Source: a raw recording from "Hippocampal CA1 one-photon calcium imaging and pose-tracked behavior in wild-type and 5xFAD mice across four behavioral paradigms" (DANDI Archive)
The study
A collection of 201 sessions from 47 mice in open fields and a contextual fear task, made for asking how CA1 cells represent place, movement, objects and context across days, genotypes and treatments (saline or MK-801).

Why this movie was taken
It is one recording of many, not chosen for what it shows. Wild-type male F34, 12 months, moves freely on its 5-min first exposure to a fear-conditioning chamber, a week before any shock or injection in this task (its MK-801 group label refers to later). Dorsal CA1 is filmed through a GRIN lens with a head-mounted one-photon miniscope; GCaMP6s brightens as calcium rises. Left: fluorescence. Right: local dF/F above each pixel's 30th percentile, diffuse background removed, black 0 to white +35%; field-wide changes show only on the left. The clip runs 0-59.43 s, starting 175 s into the session; 178 frames, about 0.34 s apart, each averaging 10 raw frames, so faster events are blurred. Pixels 2.5 µm. Rigid motion correction only; no bleaching correction. Scored freezing: 23.6-24.6 and 26.1-27.3 s. Body motion index (2-s means) is highest at 2-4 s (841), with another high at 44-46 s (583). The animal is not visible.

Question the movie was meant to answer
Where and when does calcium change across the CA1 field, and does this relate to movement or freezing?

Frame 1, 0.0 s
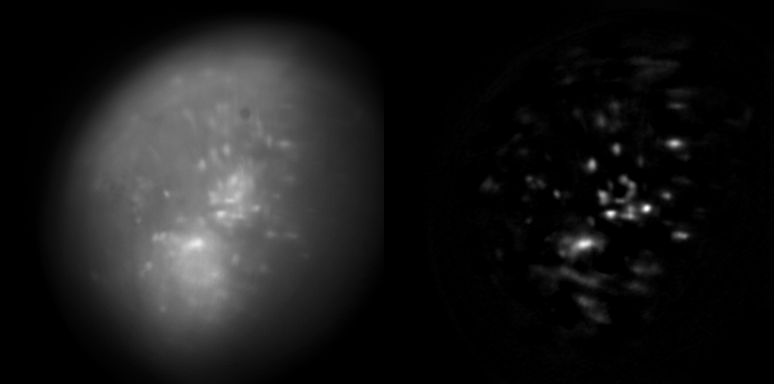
Dorsal CA1 is the hippocampus's main output stage, where a thin sheet of pyramidal cells receives input from CA3 and entorhinal cortex while local interneurons keep firing sparse. When a pyramidal cell fires a burst, calcium enters through voltage-gated channels and GCaMP6s brightens, then fades over a second or more, so each flash is a slow, smoothed trace of spiking. In other work, many of these cells fire at particular places, and different subsets are recruited in different contexts. Here a wild-type mouse is exploring a new chamber before any shock, so the recording can ask how activity relates to movement and brief immobility, but not to a learned fear memory.

At this moment a scattered minority of sites is above its own baseline. Compact, roughly soma-sized spots, probably single neurons, are active around the centre of the field, several of them crowded into a broken ring. The stretched spots toward one side probably owe their shape to lens aberration. A broader bright patch nearby and faint bands beyond it may be overlapping or out-of-focus cells and processes, or vessel and tissue shifts. The raw fluorescence adds a steady glow from indicator throughout the tissue. One frame cannot show which cells are rising or decaying.

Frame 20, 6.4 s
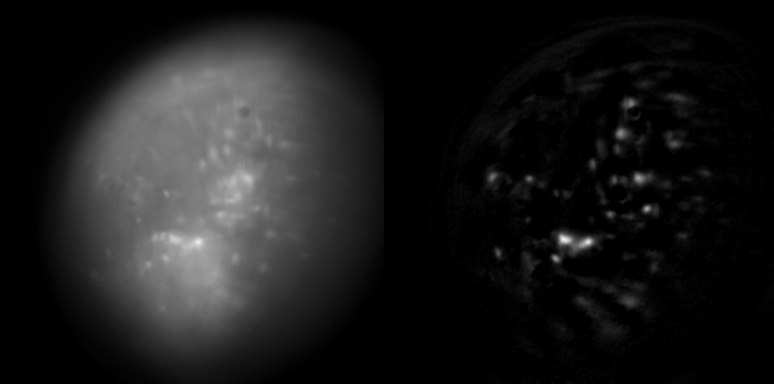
CA1 activity is passing from one sparse subset of cells to another, with no field-wide rise. Sites in the broken ring and two compact cells beside it dim over several seconds, as expected when bursts stop and calcium is pumped out and buffered. The bright cell at the ring's edge fades more slowly, probably because it kept firing for a while.

The broad patch noted earlier now looks like at least two neighbouring sources: a second focus brightens beside the first by 2 s, and both stay high, suggesting repeated firing. A small cell beyond them appears by 3.4 s, then others brighten on the far side of the ring from 4.4 s. The spot beside the dark speck is less certain, since residual motion can produce such edges.

This turnover spans the strongest movement, at 2–4 s. The mouse may be entering other cells' place fields, but without its position this remains a guess.

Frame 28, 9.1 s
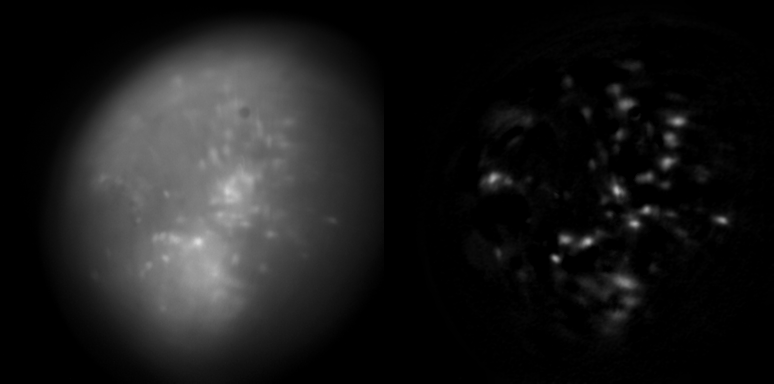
CA1 keeps handing activity between small groups of cells, and recruitment picks up toward the end of this interval. The paired sources fade gradually, as expected once bursting slows and calcium is cleared. The compact cell beneath the dark speck flares at 6.7 s and is largely down by 8.7 s, consistent with one short burst followed by slow GCaMP6s decay.

New cells rise one by one at first, then together. One beyond the speck peaks around 8 s and another beside the ring builds from 7.7 s. Then a cell within the ring, two near the first and an isolated one farther out are all at or near baseline at 8.4 s, rising at 8.7 s and bright at 9.1 s. The ring and isolated cells also brighten in the raw fluorescence, supporting real calcium entry. The broader patches are less certain and may be out-of-focus activity or a slight tissue shift.

This joint recruitment falls where the body motion index is at its lowest in the clip (8–10 s), without scored freezing, so strong movement is not required for it. Cells rising together could share input, but they lie far apart and may simply coincide by chance.

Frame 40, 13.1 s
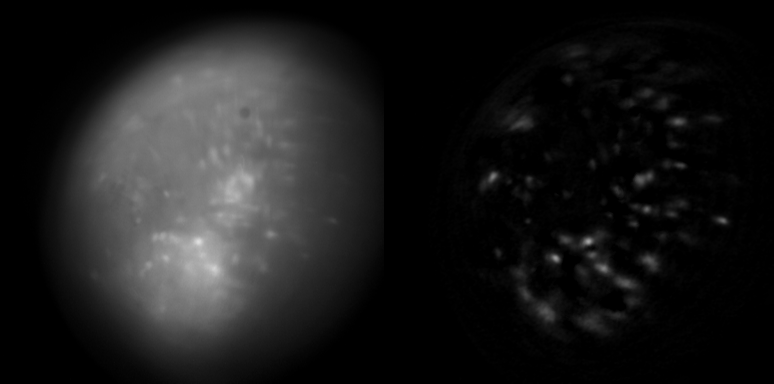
CA1 activity shifts from the upper and central cells toward the lower part of the field, again by staggered recruitment rather than a common rise. The bright central cell and its neighbours fade over about 2–3 s, as expected when bursting stops and calcium clears. A cell nearby peaks at 9.7 s and declines, while a close-set pair beside it brightens to about 10–11 s and then fades slowly, suggesting a longer bout of firing or overlapping bursts.

Lower down, a broad source rises from about 10.4 s and persists. By 13.1 s, a compact source appears between the lower cells and the older broad patch; it also brightens in the raw fluorescence, supporting real calcium entry. The three compact lower cells part ways: one stays almost level, probably through repeated spiking, one of the older pair keeps fading, and its partner dims until about 12.4 s and then brightens again, as if it fired a new burst.

The diffuse arc growing along the lower edge is more ambiguous: out-of-focus neurons or neuropil could produce it, but so could a slight focus or tissue shift. No freezing is scored here, so this turnover needs no immobility.

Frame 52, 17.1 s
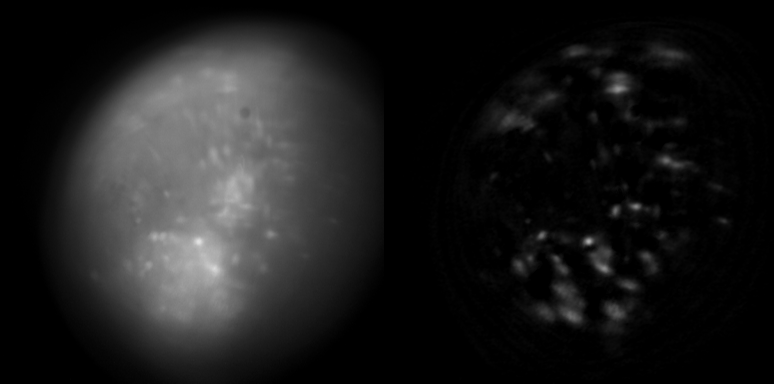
CA1 keeps replacing its active subset, with compact cells mostly going quiet until about 15 s and new ones joining from 15.8 s. The close-set central pair, a cell far to its side and one of the compact lower cells fade over 2–3 s, as expected when bursts end and calcium is cleared. The brightest lower cell stays high throughout and stands out in the raw fluorescence, so it probably keeps spiking.

A compact cell between it and the faded pair appears by 15.8 s and starts to dim at 17.1 s, just as a neighbour brightens. An upper source builds from about 15 s and a stretched one at the side from 15.8 s, both probably neurons blurred by depth or the lens.

The lower arc breaks into separate broad patches that persist, which fits several out-of-focus sources better than one continuous structure, though a small focus shift could contribute. No freezing is scored, and the raw field shows no obvious common rise.

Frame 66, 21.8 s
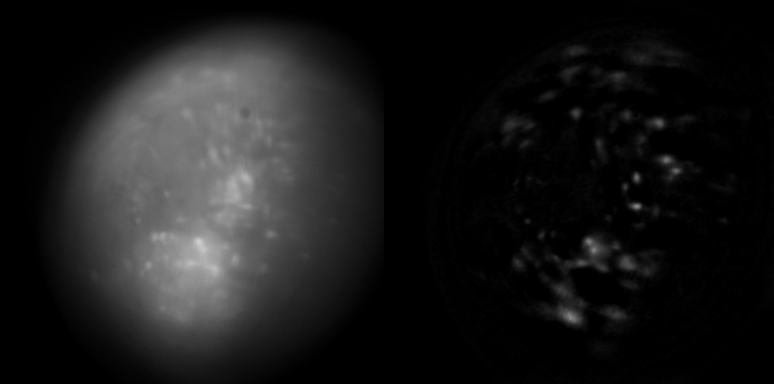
CA1 activity moves into a group of cells along the side of the field, recruited one after another rather than as a single event. The stretched side source peaks from 17.8 to 19.5 s, and a neighbour joins at 17.8 s and peaks about a second later. A compact cell nearer the centre then rises at 19.5 s and is brightest near 20.1 s. All three fade gradually, as expected when bursts slow and calcium is cleared. Their order could reflect successive place fields, but without the animal's position this is a guess.

The central cell that was brightening at 17.1 s stays high throughout, suggesting repeated spiking, while its earlier partner and the upper double source fade.

By 21.2 s a second focus and a diffuse halo brighten beside the persistent lower cell, also visible in the raw fluorescence. Adjacent and out-of-focus neurons are probably becoming active, although the simultaneous reshaping of nearby patches could include a small focus shift. No freezing is scored yet.

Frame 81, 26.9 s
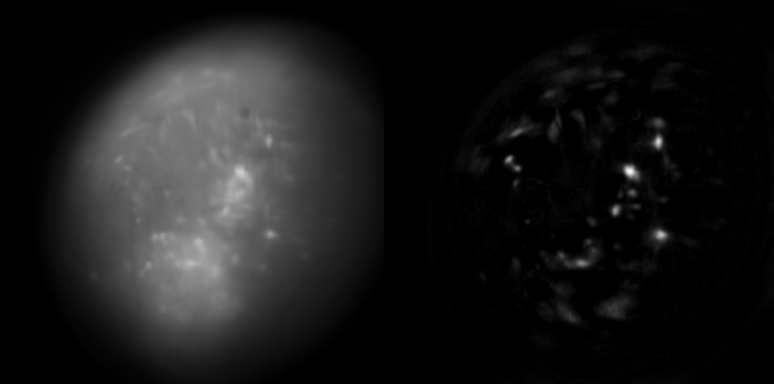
CA1 keeps recruiting new cells through both brief freezing bouts, so reduced movement does not silence the network. Most of the side group seen earlier fades by about 24 s, but the neighbour that joined it earlier brightens again near 22.5 s, before any freezing, and stays fairly bright past 25 s. Across the field, a close-set pair and a smaller neighbour are faint at 23.5 s and bright at 24.2 s, around the start of the first bout, but they stay active after it ends. They also stand out in the raw fluorescence, so real calcium entry is likely. A compact cell next to the reactivated side cell rises from baseline at 23.8 s to bright at 24.5 s, within the same bout, and brightens further near 26.9 s.

Two central cells are rising by 25.2 s, between bouts. One is brightest near 26.2 s, while the other keeps building to 26.9 s. A cell beyond them flares between 26.2 and 26.9 s, within the second bout, probably from a strong burst. The persistent lower cell and its halo finally fade.

These varied onsets argue against one shared freezing signal; two short bouts cannot rule out cells tuned to immobility. In other work, place cells keep firing during immobility, and about half fire more when the still animal is aroused (PMC13400744). The wedge-shaped streaks at the upper edge could be tissue or vessel shift.

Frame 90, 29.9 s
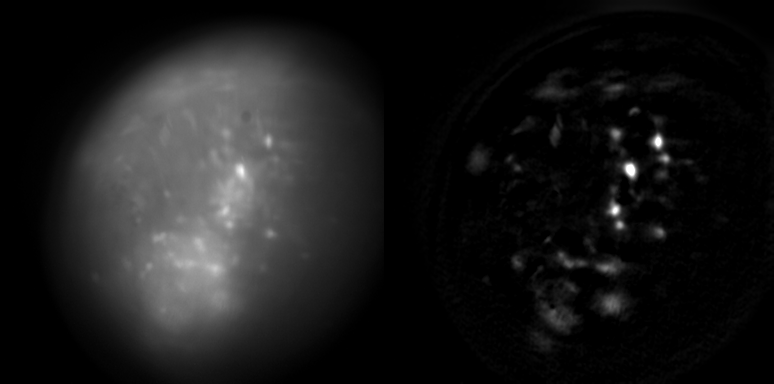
After the second freezing bout ends at 27.3 s, CA1 keeps recruiting cells, some of them for a second time. The cell that flared within that bout fades over about 3 s, as expected when firing stops and calcium is cleared. The close-set pair across the field also dims.

The stretched side source that peaked near 19 s brightens again from 27.9 s, with the same shape and place, so the same neuron probably fires another burst; its thin extension may be a process or a neighbouring source. Between 28.2 and 28.9 s, one central cell brightens sharply along with a neighbour just below it; both stay high, and their joint onset could mean shared input or optical overlap.

By 29.9 s the main central cell and the compact side cell brighten abruptly again, gaining roughly a third and a fifth in the raw fluorescence, which suggests renewed bursts. At the same moment the dark speck, probably dirt in the optics, slides about 4 µm against the tissue and the lower patches reshape, so a tissue shift may contribute, but so large a gain in two compact cells is hard to explain that way. Recruitment soon after freezing could accompany renewed movement, but similar turnover occurred before and during the bouts.

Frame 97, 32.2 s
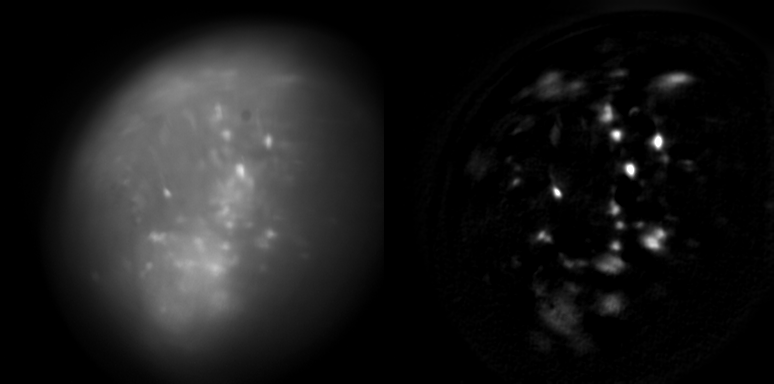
CA1 recruits another staggered set of cells while some of the earlier ones keep firing. An isolated cell, well apart from the central group, flares by 30.2 s, is brightest around 30.6–30.9 s and then slowly dims, as expected after a short burst. A faint thin extension brightens and fades with it, perhaps calcium in one of its dendrites, though a neighbour's process could overlap. A cell above the main central one rises just as fast, and a source beyond it follows by 30.6 s; all three also show in the raw fluorescence.

The pair that rose together before 28.9 s now fades. A cluster to their side builds from 30.6 to 32.2 s and resolves into at least two foci, probably adjacent neurons. The main central and side cells stay high, which favours renewed firing over a momentary focus shift. The elongated patch growing at the upper edge is less certain and may be out-of-focus cells or tissue shift. No freezing is scored here.

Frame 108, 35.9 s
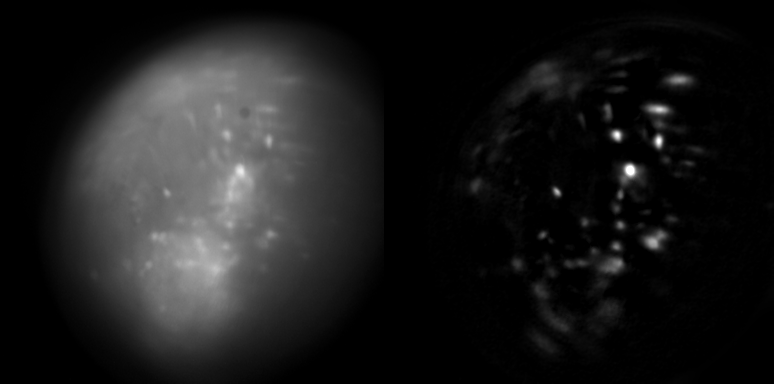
CA1 mostly sustains its existing active cells until about 34 s, then recruits a few more. The main central cell and the side cell stay bright, probably through repeated spiking, while the cell above the main one brightens again by 33.6 s, holds to about 34.6 s and is dimmer by 35.9 s. The isolated cell fades smoothly with no second rise and keeps about half its peak signal 5 s later. That is slower than the roughly 3-s half-decay of many cells here, so either it clears calcium slowly or sparse spiking prolongs the signal.

A small cell between the isolated cell and the central column, and another within that column, appear by 34.2 s. A stretched source above the side cell is faint at 34.6 s and bright by 35.3 s, also in the raw fluorescence, so calcium is probably rising in a neuron there.

By 35.9 s the main cell gains a halo, and the whole field's diffuse glow jumps by about 10% within 0.7 s. Neuropil or neighbouring neurons could contribute, and movement is fairly high at 34–36 s. However, the lower patches and side streaks reshape and the tissue slips against the optics in the same step, so a focus or tissue shift is probably a large part of it. No freezing is scored.

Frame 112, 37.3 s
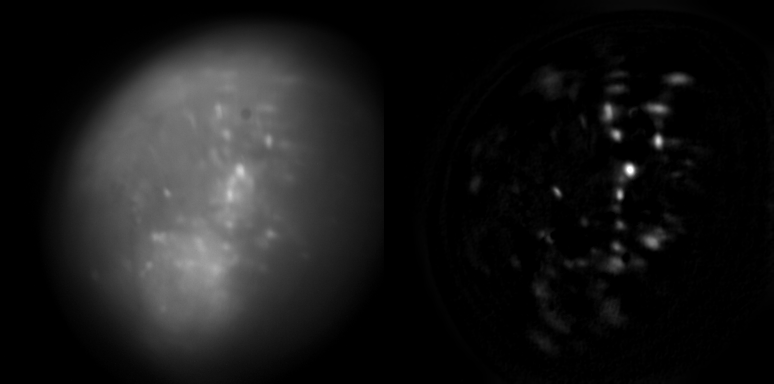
CA1 adds two active cells next to ones that are already firing, while much of the earlier group quiets. A compact cell just below the main central cell is faint at 36.3 s and bright by 36.6 s, also in the raw fluorescence, then holds to 37.3 s. An elongated source above the cell over the main one strengthens over the same steps, as that cell slowly dims. Both rises probably report new bursts, since neither fades when the surrounding haze does. Their near-coincidence could mean shared input, but one pair is weak evidence.

The main cell stays high, so it probably keeps spiking, while the stretched sources, the isolated cell and the small cells nearby decline gradually.

The halo and the diffuse upper-edge signal weaken sharply between 35.9 and 36.3 s, largely together. This supports a brief focus or tissue shift more than neighbouring neurons or neuropil, whose GCaMP6s signal should decay more slowly. No freezing is scored.

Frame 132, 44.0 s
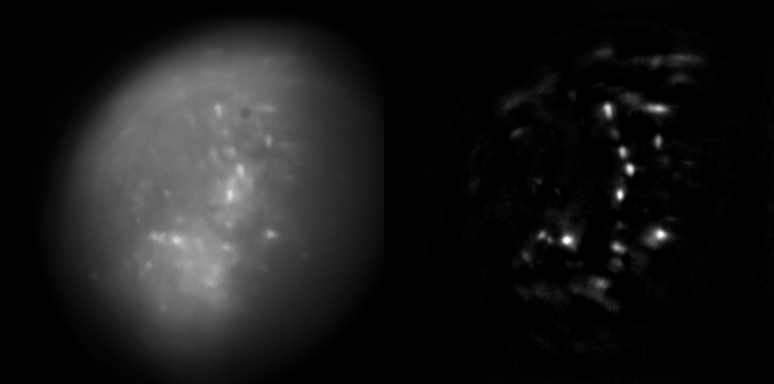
CA1 reactivates cells that fired earlier in this clip while adding new ones, so its active subset is partly recycled. The cell just below the main central one brightens to about 38.3 s, fades until 43.0 s and is bright again by 44.0 s, also in the raw fluorescence. That rise after a near-complete decay supports a second burst. The main cell stays high, probably through repeated spiking, while the isolated cell decays to near baseline.

Onsets remain staggered: a lower cell brightens by 39.6 s, the elongated upper cell regains strength by 40.6 s, and a cell directly above the main one appears by 41.6 s. Then one focus of the side pair brightens by 43.0 s. Across the field, a lower cell at the site of one of the paired sources from the first seconds builds from 41.6 s and is brightest at 44.0 s, when smaller neighbours join; the same neuron probably fires again after more than half a minute. Its diffuse halo may be out-of-focus neuropil.

These rises come while movement falls to one of its lower levels (42–44 s), so strong movement cannot account for them. No freezing is scored.

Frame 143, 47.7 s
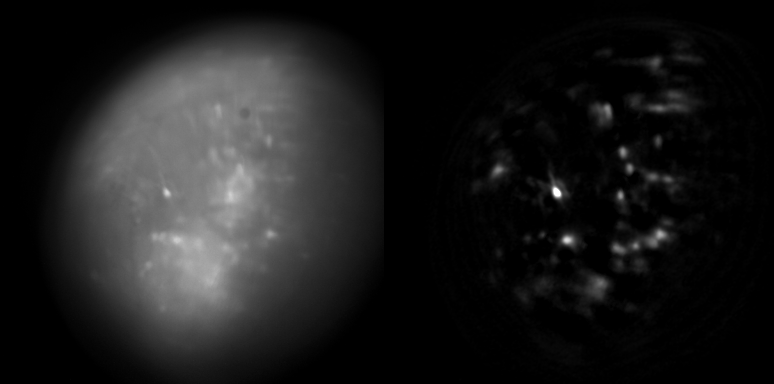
CA1 produces its most striking single-cell event here, during the 46–48 s movement high, while its older active group winds down. The isolated cell that flared near 30.5 s, barely above baseline at 47.0 s, is strong by 47.3 s and intensely bright by 47.7 s, in the raw fluorescence too, with thin processes radiating from it. Its position and shape match the earlier event, so one cell probably fired again. One long process lights up with the soma, so calcium probably rose in its dendrites as well, as expected from a strong burst. In other work, dendritic plateau potentials can accompany such bursts and create new place fields, yet large somatic transients often create none (PMC12483510); this movie cannot tell. An interneuron is also possible, since the promoter does not restrict GCaMP6s to pyramidal cells.

The central column mostly fades; one of its cells brightens at 45.0 s, before the high, and then declines. The bright lower cell dims slowly. A far-side source builds from 46.3 s. Compact cells therefore show no common rise, but the diffuse fluorescence of the whole field climbs about 9% from 43.6 to 47.7 s, with its steepest step near 47 s. In other microendoscope recordings such glow mixes out-of-focus cells, neuropil, blood-flow changes and focus drift (PMC5871355), so a common rise in calcium is possible but not shown.

By 47.7 s, foci between the column and side pair, and a patch beside the upper cell, also brighten. These may be neurons, but the nearby blurred streaks suggest some tissue or focus shift. No freezing is scored.

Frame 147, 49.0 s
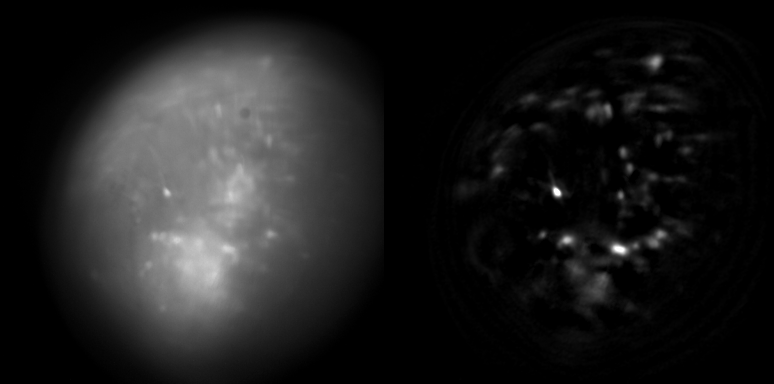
The cell that burst by 47.7 s begins to recover, and CA1 recruits another strongly active cell. Between 47.7 and 49.0 s the bursting cell's fine processes lose about a quarter to two fifths of their signal, while its soma loses only about a tenth in the raw fluorescence, which is not saturated there. Thin dendrites have a high surface-to-volume ratio and usually clear calcium faster than the soma, which probably explains the difference.

At the foot of the central column, the focus nearest the column climbs stepwise from 48.3 s to become intensely bright by 49.0 s, also in the raw fluorescence. This supports the earlier reading that it is a neuron, probably now firing repeatedly. The side pair and the column cells dim meanwhile, so neighbours are not driven together.

The diffuse glow of the whole field climbs a further 4–5%, so the rise that began before the movement high outlasts it. A source near the upper edge brightens at 48.3 s and holds, probably a neuron. The arcs and streaks that appear around the same time look more like tissue or focus shift. No freezing is scored.

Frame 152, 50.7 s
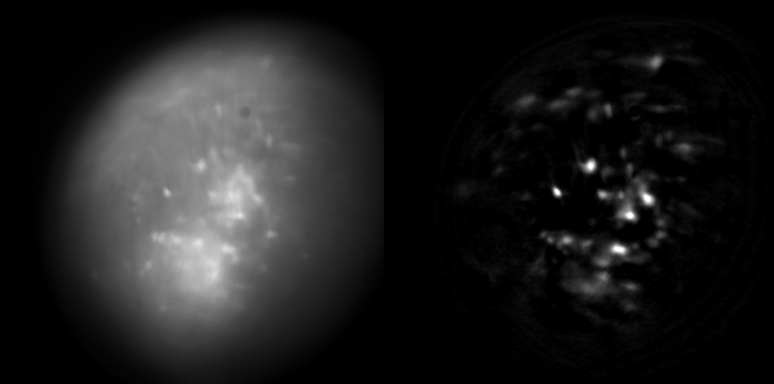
CA1 now recruits a local group of cells almost together, while the earlier strong cells wind down. Beside the lower part of the central column, a faint haze grows from 49.4 s. Two compact cells emerge there by 50.0 s and are bright by 50.4–50.7 s, with a smaller neighbour following on the column's other side. These cells could share CA3 or entorhinal input, or be neighbours whose place fields happen to coincide. About as many cells rose within a second near 30 s, over a wider area, so what stands out here is how close together they lie. The haze is probably blurred neuropil or deeper cells.

A separate cell, between the earlier bursting cell and the column, appears by 50.4 s and is intensely bright by 50.7 s. Its site was fading from earlier activity when the clip opened, so it is probably a reactivated neuron. It and the new group also brighten in the raw fluorescence, and their stepwise build-up favours calcium entry over a focus shift, though lower patches reshape too. The field's diffuse glow, which had been climbing, levels off.

The earlier bursting cell's signal narrows as its process fades further, so its soma is probably now clearing calcium. The foot cell also dims slowly. No freezing is scored.

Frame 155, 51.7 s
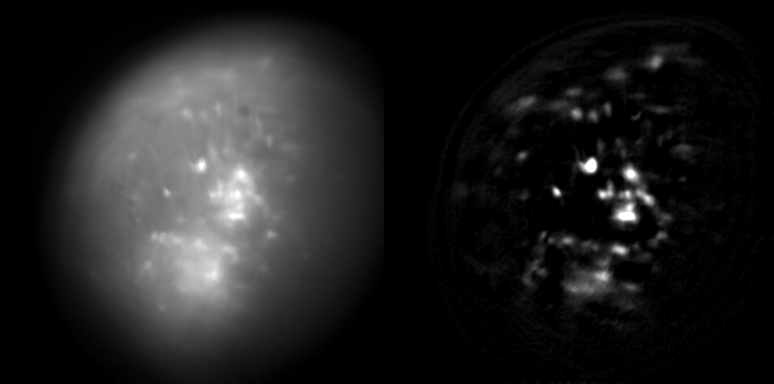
The locally co-activated CA1 group keeps growing, but its cells no longer follow a common time course. The lower of its two compact cells broadens and brightens by 51.0 s and stays intense, probably through repeated spiking and perhaps with an adjacent neuron joining. The upper one dims from its 50.7 s level. Small neighbours line up across the column by 51.0 s, and a cell above them goes from faint at 51.4 s to bright at 51.7 s, also in the raw fluorescence. This divergence suggests that any shared input is at most partial.

The cell between the earlier bursting cell and the column brightens further by 51.4 s. Thin processes beside its soma are probably dendrites carrying calcium. The earlier bursting cell and the foot cell keep fading.

Farther off, an isolated small cell and two upper cells also appear, so recruitment is not purely local. Simultaneous reshaping of the lower patches and an edge at the dark speck suggest a slight tissue shift. No freezing is scored.

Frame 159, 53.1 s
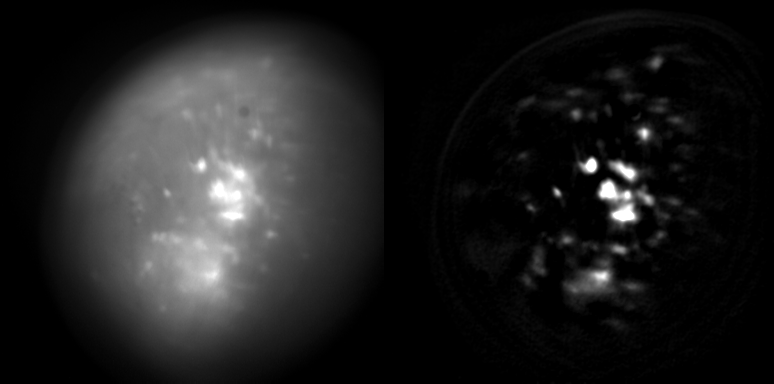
The local CA1 group recruits its strongest members yet, again one after another, so its activity now spans both sides of the central column's lower part. The small neighbours on the side nearer the earlier bursting cell start to brighten by 52.4 s and merge into one intense signal by 53.1 s, also in the raw fluorescence. Their calcium probably rises through sustained bursting in two or more adjacent neurons. The cell above, bright since 51.7 s, gains an extension by 52.7 s that strengthens by 53.1 s, more likely an overlapping neighbour than a dendrite. The lower compact cell stays intense.

Beneath the dark speck, a cell appears faintly at 52.4 s and is bright by 53.1 s, so recruitment also reaches beyond the group.

The earlier bursting cell, the isolated small cell and several upper and lower sources fade meanwhile, which argues against a field-wide rise. Staggered onsets over about 3 s fit partly overlapping inputs or place fields, but position is unknown. No freezing is scored.

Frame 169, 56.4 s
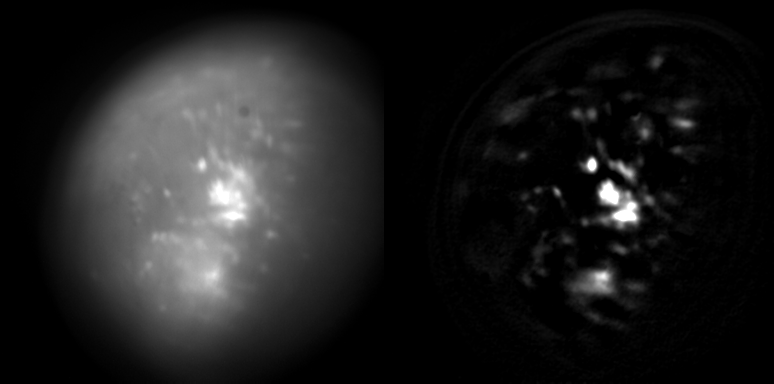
The local CA1 group now sustains its activity rather than recruiting strong new cells. The merged signal beside the lower column and the lower compact cell stay intense for over 3 s, probably because repeated bursts keep refilling calcium as it is cleared, although saturation at their centres, in the raw image too, could hide some decay. A small neighbour of the lower cell strengthens by 54.7 s and holds, and a thin band links that cell to a side spot by 55.4 s, perhaps a dendrite or a row of dim neurons.

Other cells drop out: the one beneath the dark speck fades from about 54 s, consistent with one short burst, while the cell above and its extension dim slowly together. The isolated small cell first seen near 51 s brightens again at 53.7 s and then fades, so it probably fired a second burst. A stretched source beyond the speck, near one last active around 9.5 s, is up by 53.4 s and strengthens from 54.7 s, also faintly visible in the raw fluorescence.

The ring around the fading cell and the diffuse upper-side patch emerge together from 55.4 s, so a slight focus shift is likely. No freezing is scored.

